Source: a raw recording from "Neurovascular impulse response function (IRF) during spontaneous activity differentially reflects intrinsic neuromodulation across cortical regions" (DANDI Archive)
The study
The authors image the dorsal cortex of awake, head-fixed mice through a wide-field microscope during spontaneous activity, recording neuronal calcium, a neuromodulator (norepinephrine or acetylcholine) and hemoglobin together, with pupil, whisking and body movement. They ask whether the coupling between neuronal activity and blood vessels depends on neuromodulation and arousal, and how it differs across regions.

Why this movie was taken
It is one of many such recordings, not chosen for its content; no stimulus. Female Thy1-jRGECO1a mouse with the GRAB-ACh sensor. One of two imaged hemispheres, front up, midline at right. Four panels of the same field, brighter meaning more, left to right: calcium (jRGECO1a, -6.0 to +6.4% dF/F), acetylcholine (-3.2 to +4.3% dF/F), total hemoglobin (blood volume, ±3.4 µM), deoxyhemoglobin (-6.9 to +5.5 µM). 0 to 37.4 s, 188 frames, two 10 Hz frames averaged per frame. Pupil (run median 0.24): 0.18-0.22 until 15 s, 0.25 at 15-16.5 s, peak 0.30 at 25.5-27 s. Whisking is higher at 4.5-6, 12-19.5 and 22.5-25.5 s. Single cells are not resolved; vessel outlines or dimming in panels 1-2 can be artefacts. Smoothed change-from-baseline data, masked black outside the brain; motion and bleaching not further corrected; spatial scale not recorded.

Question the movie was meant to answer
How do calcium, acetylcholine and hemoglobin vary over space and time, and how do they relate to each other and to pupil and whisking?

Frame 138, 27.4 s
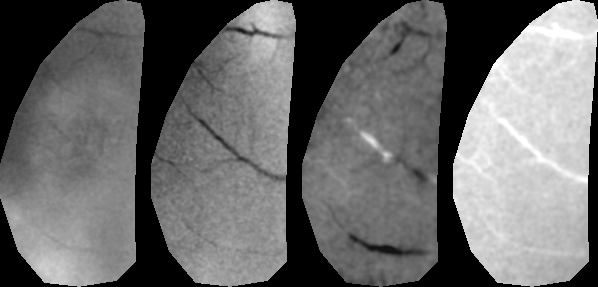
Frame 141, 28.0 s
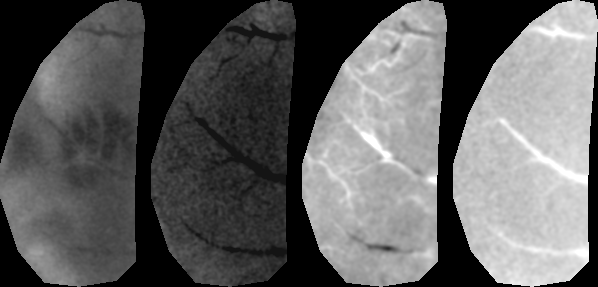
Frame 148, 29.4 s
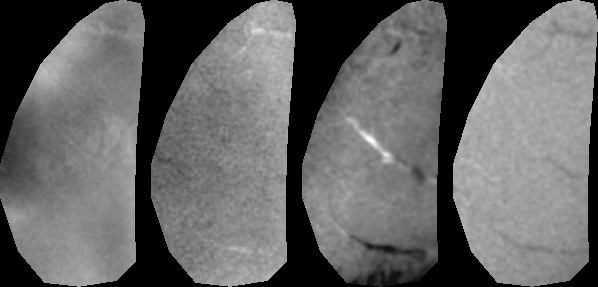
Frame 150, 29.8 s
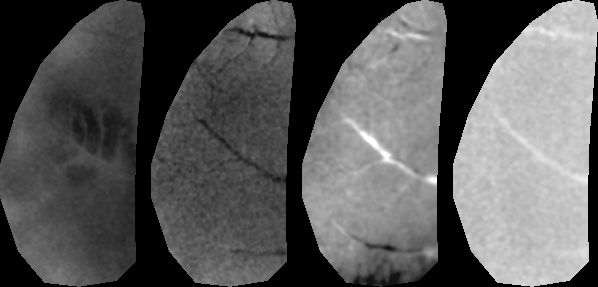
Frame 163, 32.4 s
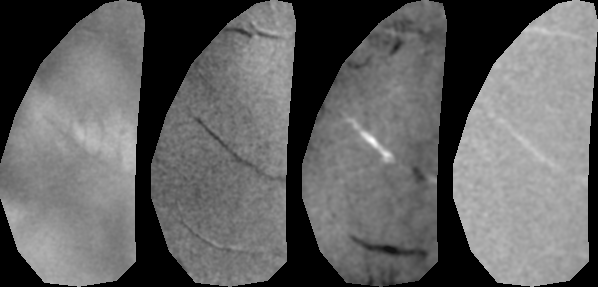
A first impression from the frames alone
Deoxyhemoglobin overshoot appears in probable pial arteries, suggesting a drop in arterial oxygenation and not only reduced local inflow. Seen: at 27.4-27.6 s the near-uniform deoxyhemoglobin excess, partly beyond the display range, includes fine lateral branches as well as the large probable veins. They lie roughly where branches gain blood volume at 24.4 and 28.0 s, which the notes call pial arteries; matching dark branches appear in the sensor map. Established: healthy arterial blood is nearly fully oxygenated, so constriction with continuing tissue oxygen use should load veins and parenchyma, not arteries. Inference: a systemic event, such as a breathing pause or shallow breathing after the active bout ends at about 25.5 s, could lower arterial saturation everywhere at once. That would explain the uniformity and why overshoot size does not follow the preceding dilation, without noradrenergic constriction. Accompanying veins or unmixing error are serious alternatives.

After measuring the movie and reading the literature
Oxygen-poor blood surges start in probable arteries
In one resting awake mouse, surges of oxygen-poor blood over the brain surface usually showed up in probable surface arteries (16 of 19 surges in two recordings) slightly before the surrounding tissue, as if incoming blood briefly carried less oxygen, but three other mice did not clearly show this order and breathing was not recorded.

What was not tested comes first: breathing, blood oxygen saturation, flow, vessel identity by two-photon and raw reflectance are not in these data. The cause is therefore open. And in three other mice the artery-first order was close to even (20 of 33 peaks), so the claim is limited to mouse Thy1_207.

In that mouse, after an active bout, deoxyhemoglobin over the hemisphere swings from -5.0 to +4.6 uM in under three seconds, and rises again at 36 s. The first reader noticed that fine side branches brighten as well as the large veins. They do. The branch entering at the lateral edge is the line that swells at 24.4 and 28 s; both profiles peak within half a pixel, and the excess is about fifteen times the background spread in both events. Across all dilating branches it holds in 12 of 17 in the first event but only 9 of 17 in the second.

Timing adds to this. The branch peaks 0.15-0.2 s before the flanking tissue and about 0.6 s before the large veins in both big events, and leads tissue in 8 of 9 peaks. Pooled segments away from veins lead in 9 of 10, and in 7 of 9 in the same mouse's other hemisphere and run. At one tissue level the branch is in excess on the rise and in deficit on the fall. A passing volume of less-oxygenated blood would look like this; loading during reduced inflow would not be expected to start in arteries.

Against it: blood volume falls 0.6 s before the peak, so constriction is present. Hemoglobin is estimated with fixed light paths, and blood volume alone at several lags explains 50% of the lateral branch and 71% of the pooled signal; tissue deoxyhemoglobin and its rate raise this to 79% and 83%. Leakage could still supply part. The lead is one displayed frame, is not significant before 22 s, and vanished with a cruder artery mask. The dark lines in the acetylcholine map are not a second witness.

The principle is known: in resting awake mice pial-artery oxygen follows seconds-long breathing changes, and arterial blood is reported not saturated (PMC6893036). That removes the first reader's premise of full saturation but makes a breathing cause plausible. The new part is the ordered passage seen in wide-field maps of this dataset. The record does not mention it; the paper could not be opened.

Verdict: observation confirmed; arterial desaturation about even odds in this mouse, cause untested. A breathing trace with raw reflectance or arterial two-photon oxygen would decide.

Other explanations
1. Constriction and reduced inflow with ongoing oxygen use as the whole explanation (about 0.25). For: HbT trough 0.6 s before the HbR peak; veins strongly loaded; order unclear in three other mice. Against: not expected to put excess HbR first in arteries, unless slow flow lets pial arteries lose oxygen on the way, which was not tested.
2. Unmixing or path-length leakage from changing vessel calibre (about 0.2). For: branch HbR and HbT contrast anticorrelate (-0.48), HbT leads HbR, HbT lags alone explain 50-71%, fixed global path lengths are used. Against: same-time HbT coefficient falls to about -0.1 once tissue HbR is included; tissue HbR and its rate raise R2 from 0.50 to 0.79 (lateral branch) and 0.71 to 0.83 (pooled); second event has little branch HbT change. Not excludable without raw reflectance.
3. The branches are veins, or a vein runs alongside (about 0.1). For: centroid offset 0.25-0.6 px. Against: strong dilation and timing 0.4-0.6 s ahead of large veins.
4. Illumination drift or motion: would not give a vessel-specific ordered sequence; unlikely, not tested on raw data.

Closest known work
PMC6893036 (opened), the nearest: awake head-fixed mice; breathing-linked oxygen changes reach pial arteries, tissue and veins, including seconds-long spontaneous transients at rest (Fig 4f). Same principle. What is left as new: overshoots of wide-field HbR in this dataset that appear in probable arteries, then tissue, then veins, in one mouse; no breathing trace to link them.
PMC11931294 (opened): artery and vein hemodynamics at locomotion; passages read concern HbT falls in draining veins, not arterial desaturation.
PMC4922613 (opened): global hemodynamic component linked to pupil; 530 nm only, no arterial oxygenation.
PMC11177117 (opened): method only.
PMC7673396 (abstract only): BOLD time lags resemble perfusion pattern; fMRI, no pial vessels.

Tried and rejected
Automatic artery mask from HbT covariance alone: zero lag and no significant lead; it included vein edges, so it was replaced by segments where HbT contrast exceeds HbR contrast and a traced branch. The lead thus depends on vessel classification. Per-pixel lag map: arteries not separable from local tissue in main (-0.016 against -0.013 +- 0.006 s); only late veins and a lateral-front-early gradient, which may be regional vascular timing. Sensor panel as second witness: rejected, hemoglobin-corrected. Segment tests: artery earlier than vein p=0.0008 main, 0.007 other5, 0.03 other4, 0.08, 0.07, 0.29 others; segments are not independent, so descriptive only. In other6 arteries tended to peak after tissue (4/9, median -0.23 s).
Data handling: smoothing, averaging two 10 Hz frames and 8-bit display limit timing to about one frame and blunt peaks, but act equally on artery and tissue; the rate term survives without clipped frames. The clip is a short excerpt (about 37 s of 600 s at 10 Hz), chosen from the half with most pupil variation, so frequency cannot be judged. Unmixing upstream of the movie could have produced part of it (rival 2).

